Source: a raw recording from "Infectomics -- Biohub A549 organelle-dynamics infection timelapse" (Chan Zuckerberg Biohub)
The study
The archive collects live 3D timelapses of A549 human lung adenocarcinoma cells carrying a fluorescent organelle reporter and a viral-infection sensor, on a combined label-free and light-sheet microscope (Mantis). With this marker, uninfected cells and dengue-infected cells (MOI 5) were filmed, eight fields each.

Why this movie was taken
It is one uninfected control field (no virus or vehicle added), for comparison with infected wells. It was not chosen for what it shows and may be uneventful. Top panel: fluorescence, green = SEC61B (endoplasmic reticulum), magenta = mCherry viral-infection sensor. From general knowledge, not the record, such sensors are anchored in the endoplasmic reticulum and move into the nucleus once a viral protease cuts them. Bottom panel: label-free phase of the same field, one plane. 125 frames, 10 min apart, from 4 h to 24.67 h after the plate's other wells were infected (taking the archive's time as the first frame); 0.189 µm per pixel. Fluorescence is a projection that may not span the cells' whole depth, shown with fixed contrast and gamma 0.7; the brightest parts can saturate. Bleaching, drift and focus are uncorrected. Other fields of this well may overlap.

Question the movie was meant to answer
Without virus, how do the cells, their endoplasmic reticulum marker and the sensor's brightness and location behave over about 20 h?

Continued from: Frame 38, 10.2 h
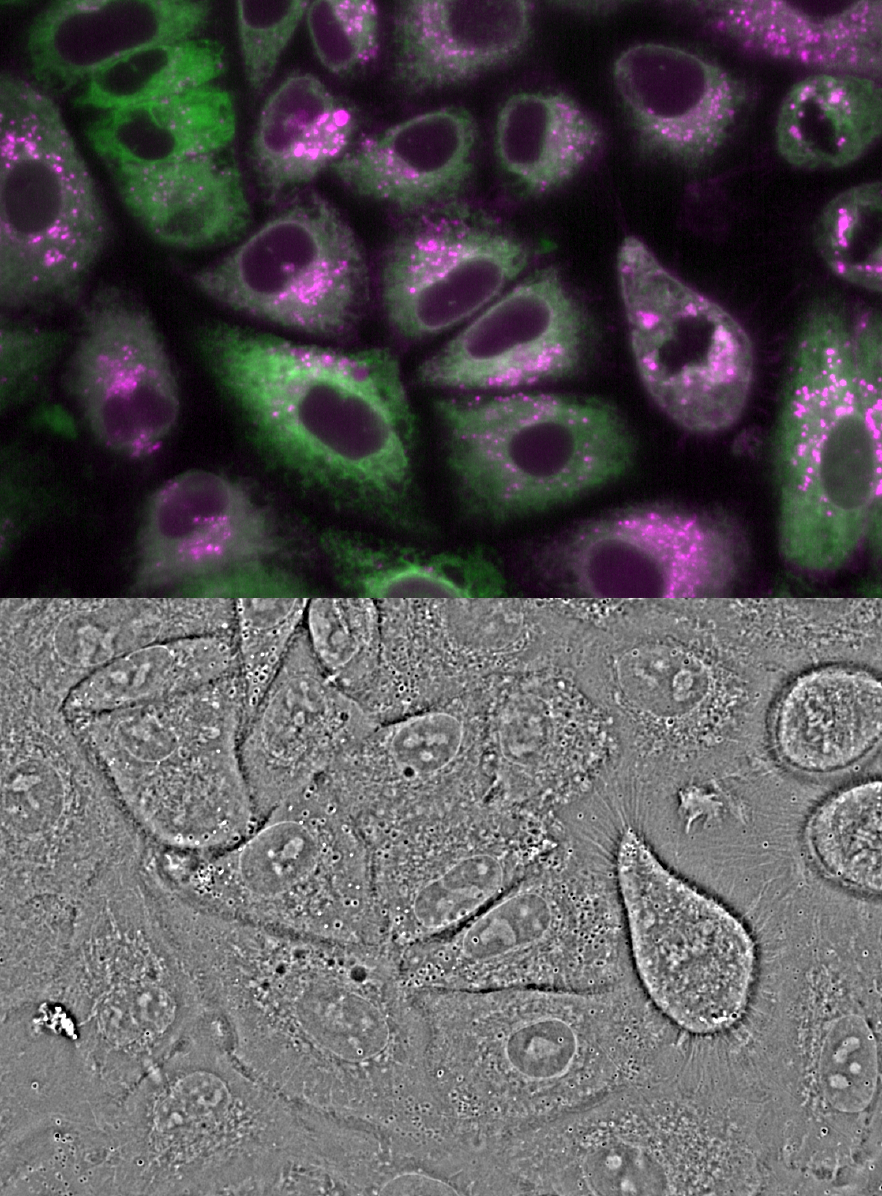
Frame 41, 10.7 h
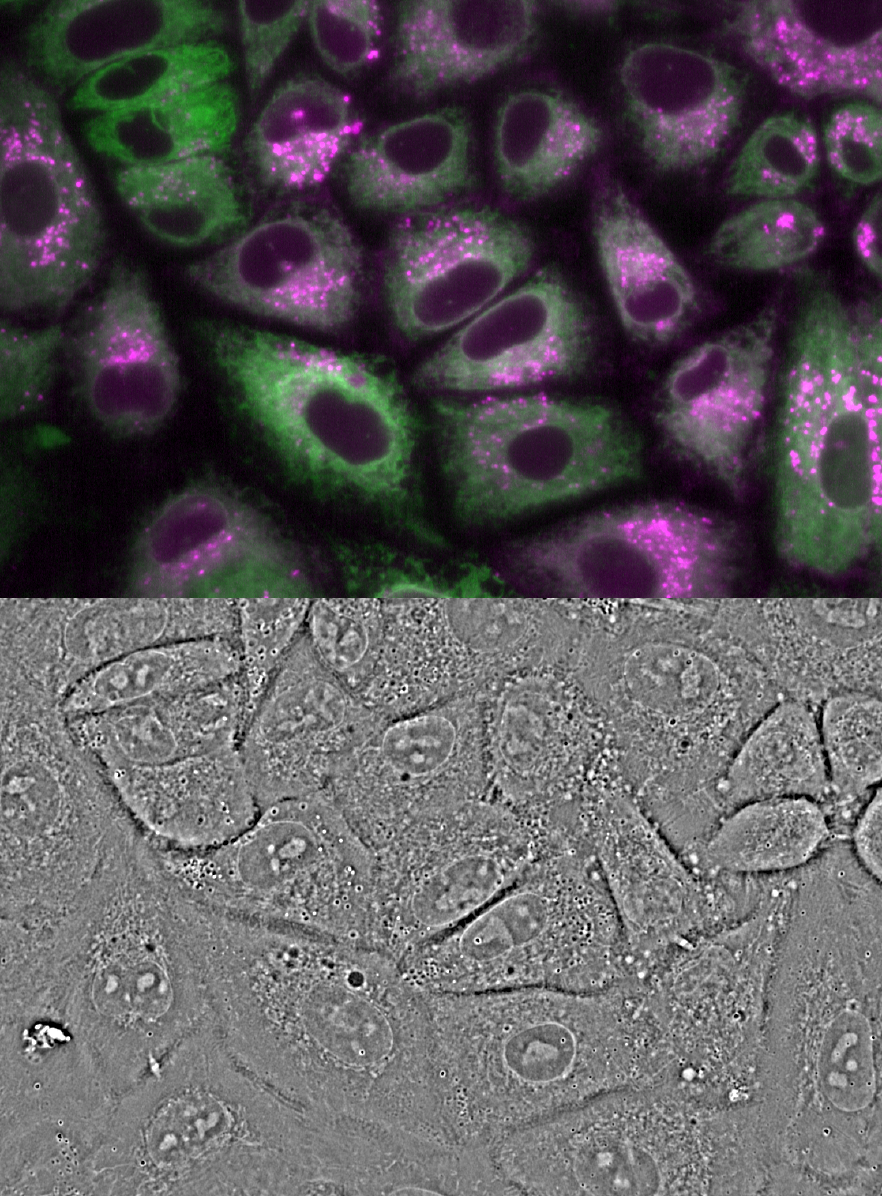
All three mitotic cells finish dividing within this half hour. The elongated cell and the upper member of the right-hand pair are both furrowing at 10.3 h; the lower member is still round then but has divided by 10.5 h. This close timing fits my guess that the pair are sisters, without proving it. From last intact envelope to visible furrow, the elongated cell took about 30 minutes, with no sign of mitotic delay.

At 10.3 h its ER-free zone runs through the narrowed waist, probably the spindle midzone between separating chromosomes. By 10.5 h each daughter has an ER-rimmed nucleus near the old cleavage plane, and these enlarge by 10.7 h. Most sensor puncta lie on the side away from that plane, probably collected by dynein around the centrosome left at each former spindle pole.

The elongated cell's daughters are already flat, perhaps guided by the retraction fibres, while the pair's daughters remain compact. The re-formed nuclei exclude the puncta. Their sensor haze, which fell by more than half in the mitotic centre, is back to about its pre-mitotic level by 10.7 h, as a small soluble pool excluded by chromosomes and then re-imported would do; it rises no higher.

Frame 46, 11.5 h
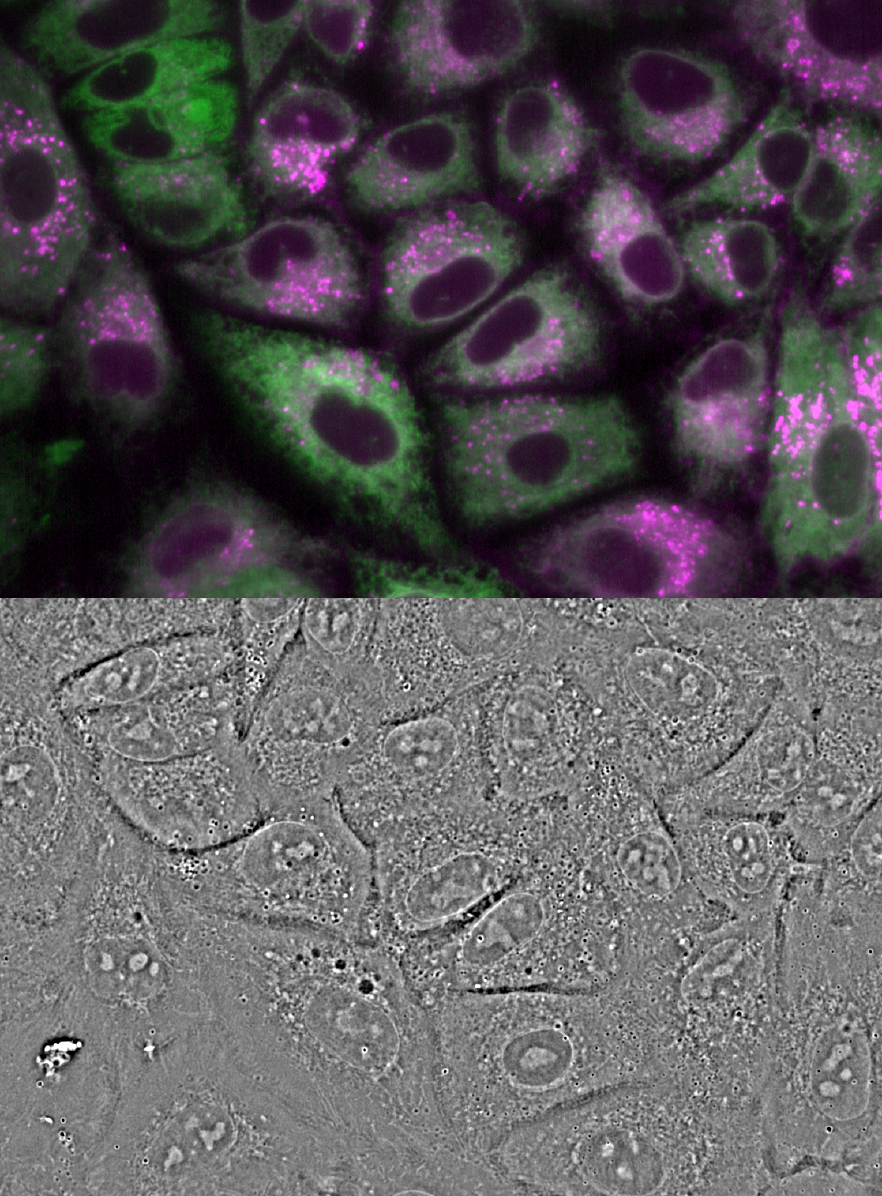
The new daughters are rebuilding interphase architecture, and the right-hand pair's daughters catch up quickly. Compact at 10.7 h, these cells spread from about 10.8 h, and by 11.5 h they lie flat, one with a long tapered extension. In the left of the lower two, an ER-rimmed nucleus becomes distinct at about 11.0 h and widens into an oval, while its tight sensor cluster loosens into puncta along the nuclear side, probably as interphase microtubules re-form.

In the elongated cell's daughters, the indented nuclei fill out into smoother ovals, as expected from nuclear import and chromatin decondensation. Distinct nucleoli are visible in phase by 11.5 h, consistent with resumed rRNA synthesis. Their sensor puncta become less prominent against a diffuse cytoplasmic signal, perhaps through dispersal or a focus change, while their nuclei gain no clear signal.

In the large right-hand cell, puncta crowd above the nucleus at 11.5 h as its margins sharpen in phase. This could be early retraction, but its nuclear outline remains intact.

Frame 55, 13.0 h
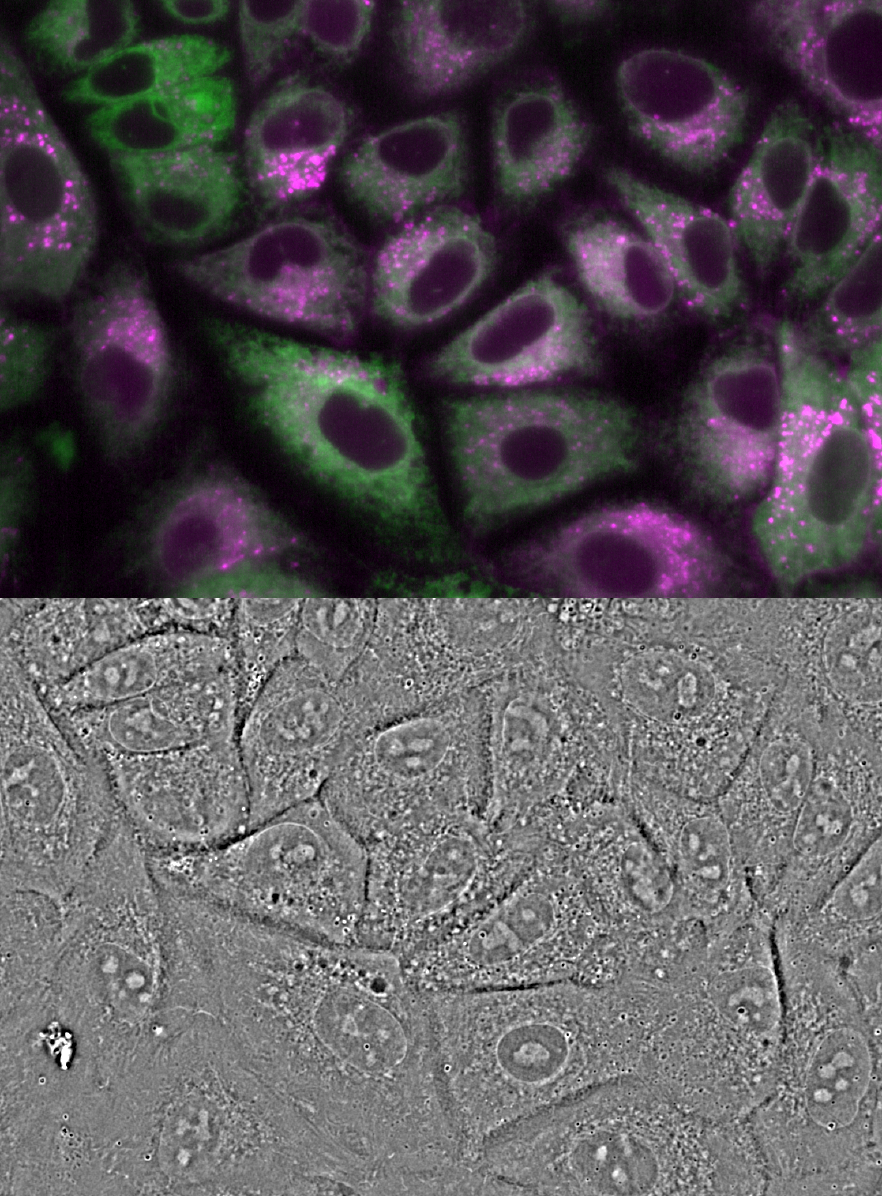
The newest daughters of the right-hand pair have moved from re-forming nuclei to jostling for space. One upper daughter withdraws its tapered extension by about 12.0 h, and the lower-left daughter shifts toward the vacated area, reaching a tip into it from about 12.3 h. This cell's nucleus lengthens as it presses against the neighbour on its other side, whose own nucleus becomes narrower, consistent with force transmitted through contacting cells and the cytoskeleton.

The large right-hand cell stays flat with an intact nucleus, so the early retraction I suspected did not lead to mitosis. It has spread slightly toward its left-hand neighbour, whose nucleus now lies against their shared border.

At the upper left edge, a cell probably divided: phase shows a rounded margin at 11.7 h, and separate nuclei occupy the area by 13.0 h, though the furrow was not resolved.

Sensor puncta disperse and regroup in the cytoplasm, probably by vesicle transport, without sustained nuclear gain.

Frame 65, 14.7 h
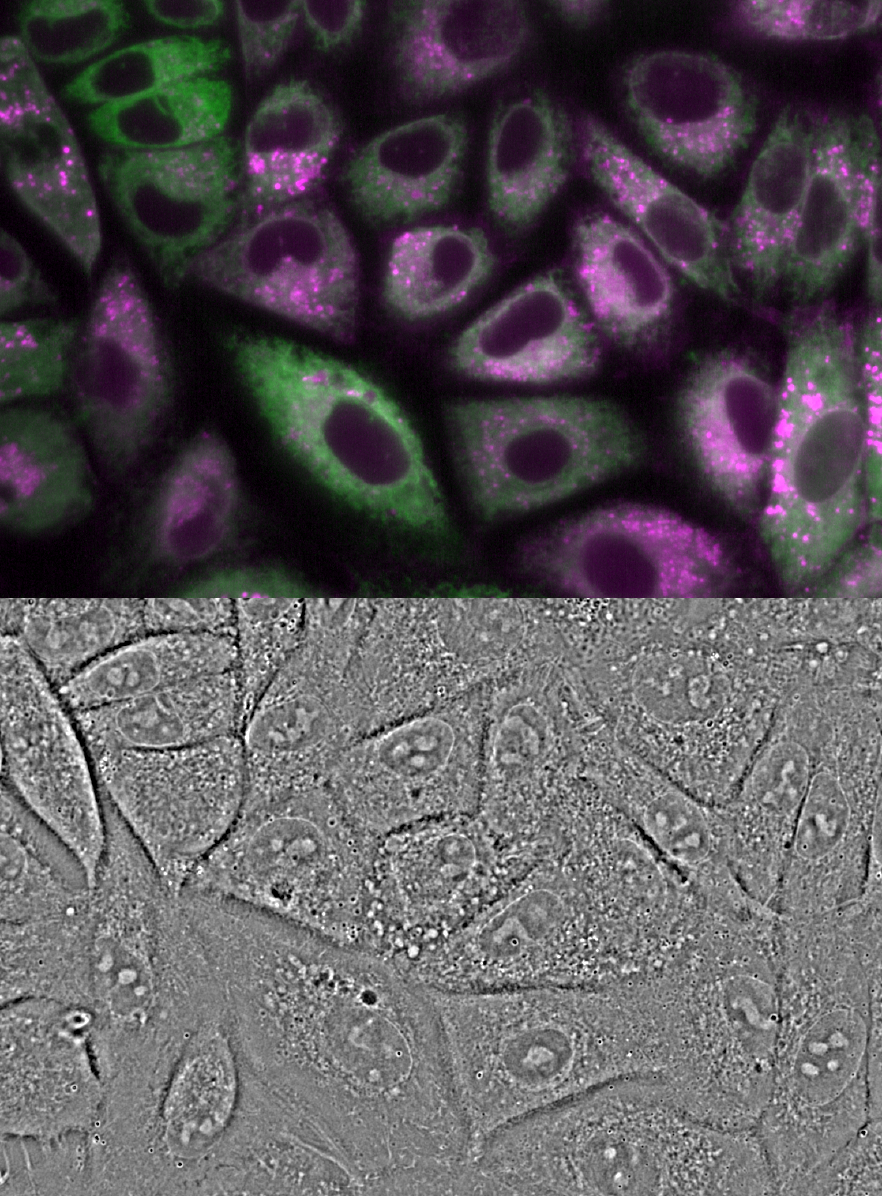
The sheet keeps cycling at its margins. The large cell at the left edge is probably entering mitosis: its nucleus stayed outlined as the cell narrowed into a spindle shape through about 14.5 h, but by 14.7 h SEC61B outlines only a ragged ER-poor zone. In the top right corner a cell lost its clean nuclear outline and pulled in by 13.5 h, and two blebbing bodies lie there at 13.8 h and re-spread from 14.0 h, so it divided, although the frame edge hides part of it. A third cell, at the lower left edge, retracts onto fibres from about 14.2 h and is compact at 14.5–14.7 h; mitosis is likely there too, but much of it lies outside the field.

Not every retraction is mitotic. The sensor-bearing cell near the bottom left drew in by 13.8 h and has stayed a small sharp-edged oval with nucleoli still visible, probably after losing adhesion. Sensor haze over its nucleus more likely comes from overlying cytoplasm in a thicker cell than from nuclear entry. A central cell also contracts from about 13.5 h, gaining beaded edges. Its ER-free nuclear patch shrinks by about 40% although phase shows a larger nucleus with nucleoli, so ER heaped over the nucleus probably narrows the profile; early rounding or stress could explain this.

In the right-hand daughters, the extension re-forms and fills with puncta, while adjoining nuclei narrow along shared borders.

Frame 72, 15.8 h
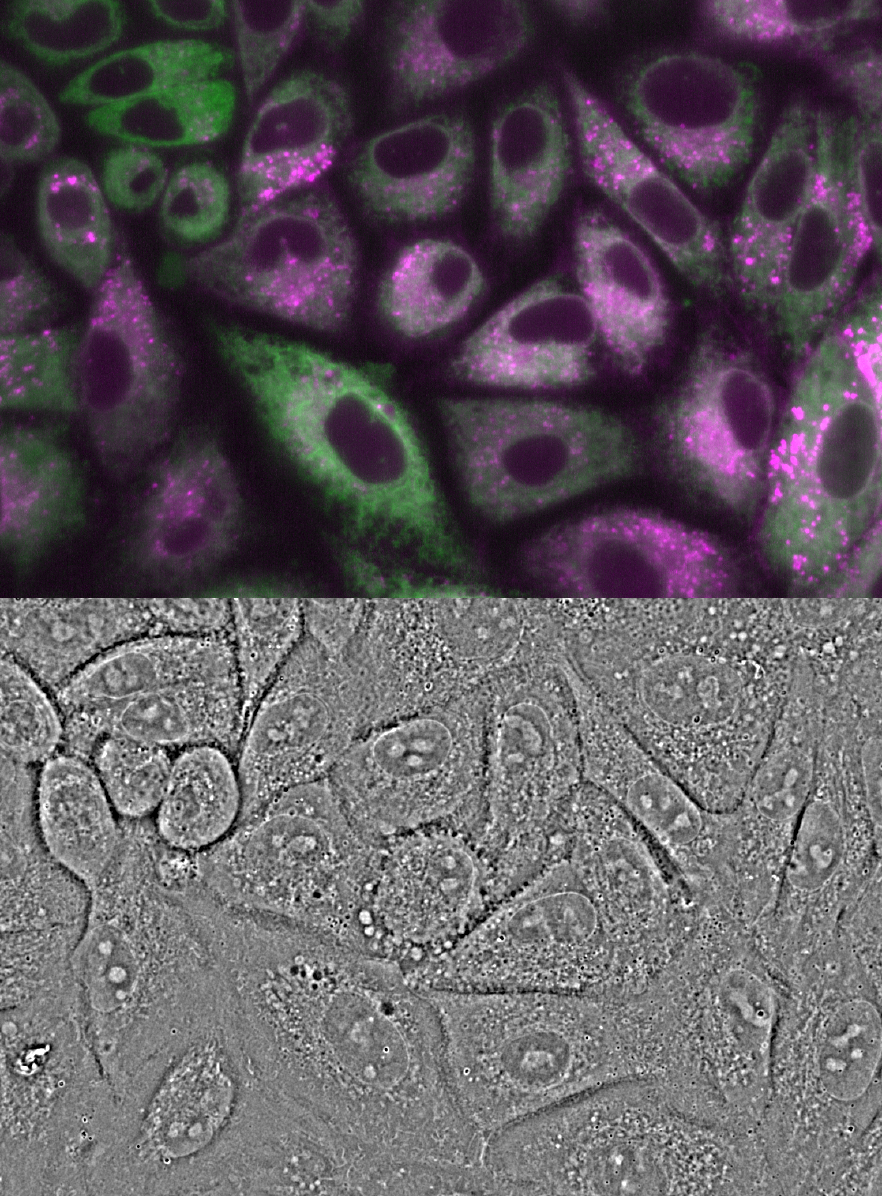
Two neighbouring cells at the upper left divide almost together, and the sheet makes room for four daughters. The left-edge cell, already without a clear envelope at 14.7 h, rounds by 14.8 h, furrows at 15.0 h and has separated by 15.3 h, confirming the mitosis I suspected. Its neighbour still had an ER-bounded nucleus at 14.7 h, but no visible nucleoli, so it was probably in late prophase. That nucleus was gone by 14.8 h and the cell had divided by 15.3 h.

ER now rims small nuclei in the daughters, which remain rounded, so nuclear rebuilding precedes re-spreading. In the lower left-edge daughter, sensor puncta gather at opposite ends of the nucleus rather than entering it.

The central contracted cell has rounded further but keeps its nuclear rim after an hour, making stress or partial detachment likelier than mitosis. The small bottom-left cell now shows a clearer nucleus ringed by sensor signal, supporting overlying cytoplasm as the source of its earlier haze.

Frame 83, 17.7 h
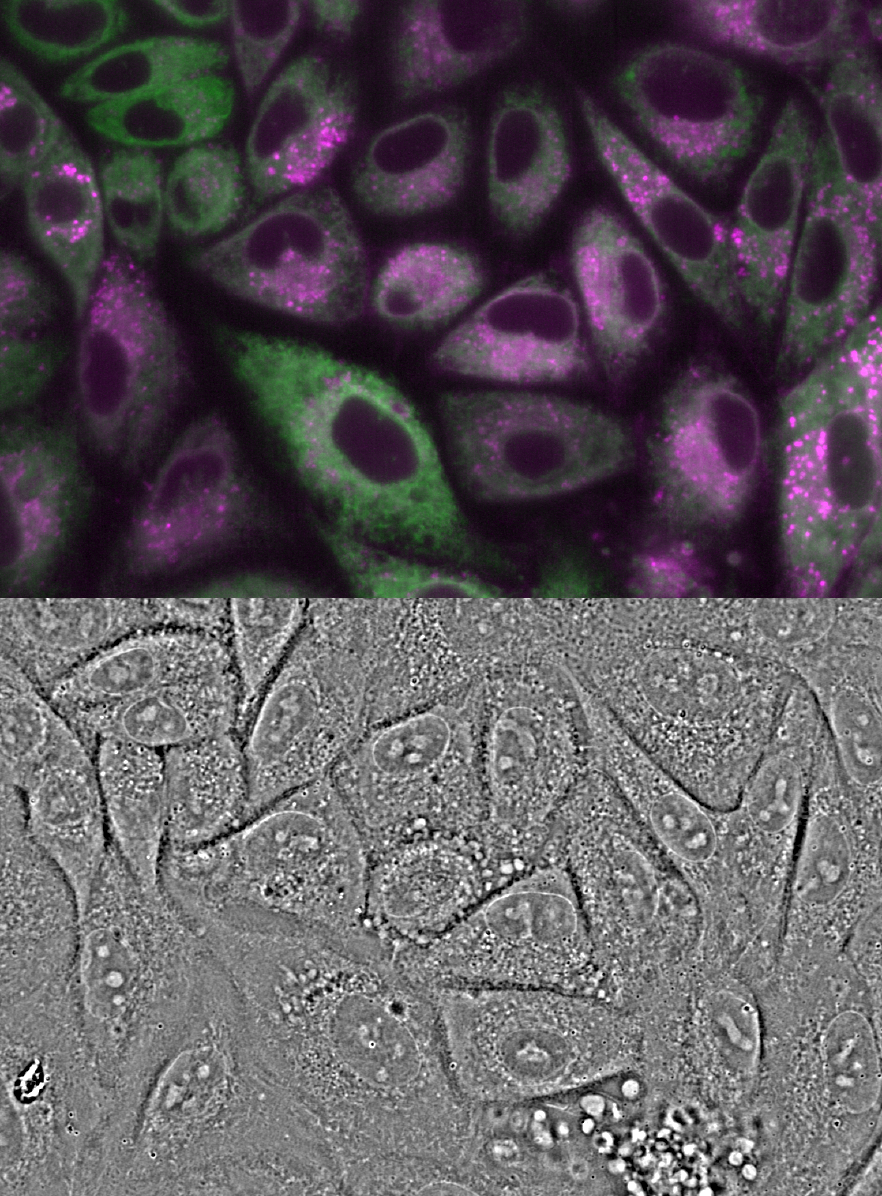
The sensor-rich cell at the lower edge is dying, probably by apoptosis. At 17.2 h it is still flat, with its nucleus darker than the surrounding sensor-filled cytoplasm. Ten minutes later it has collapsed into a blebbing ball, and by 17.7 h it is a cluster of refractile blebs and fragments, with the remaining sensor in a ragged clump. Caspase-driven actomyosin contraction would explain this speed and form, though no death marker confirms it. Without virus, this is background loss, and no clear sensor entry into the nucleus preceded it.

The upper-left daughters have re-spread only partly. They lose their rounded margins by about 17.0 h and wedge between neighbours as angular or tapered cells, their puncta still cytoplasmic. The small bottom-left cell also flattens from about 16.7 h, so its retraction was reversible.

The central contracted cell has neither divided nor fragmented. Blebs now ring most of its margin, and it has not re-spread. ER covers more of its nucleus, leaving only a small dark patch by 17.7 h. Two to three hours in this state suggests tolerated stress or partial detachment.

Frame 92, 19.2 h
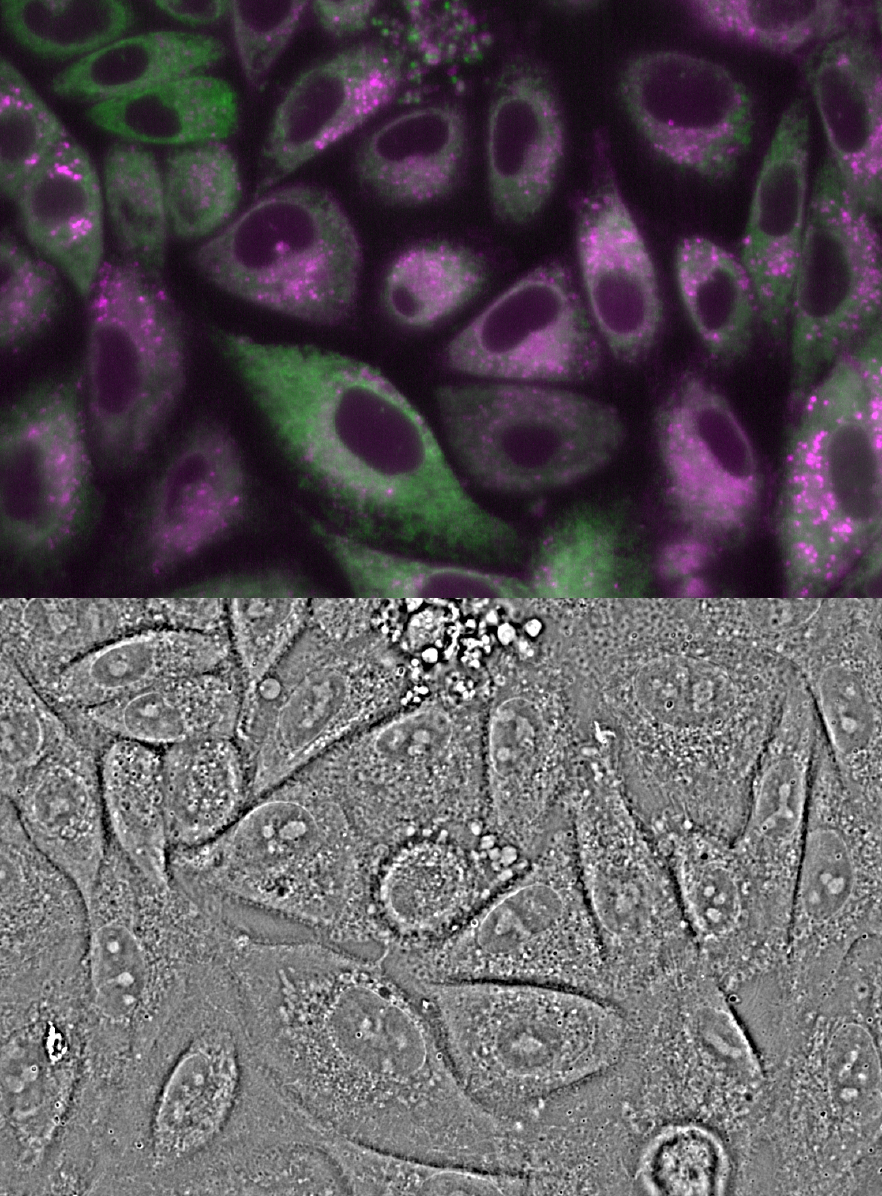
A second uninfected cell dies, and neighbours move into the space both deaths free. The sensor-bearing cell at the top edge was still flat at 17.8 h, but by 18.0 h it had burst into refractile blebs. By 19.2 h SEC61B and sensor lie in separate fragments, consistent with apoptotic dismantling of the ER. The earlier corpse condenses from scattered blebs into a single rimmed ball. A SEC61B-rich cell spreads toward that corpse from about 18.0 h, and the puncta-rich cell beside the new one lengthens toward it, probably because lost contact allows protrusion.

Among the right-hand daughters, a cell gathers its sensor cluster above its nucleus by 18.7–19.0 h and extends that way, suggesting repolarization. Its tapered neighbour then withdraws abruptly between 19.0 and 19.2 h into a small oval, nuclear rim intact.

The central contracted cell still keeps a small nuclear profile and stays beaded, becoming rounder and slightly more compact. No nucleus shows sustained diffuse sensor gain; one intranuclear spot probably marks an infolding.

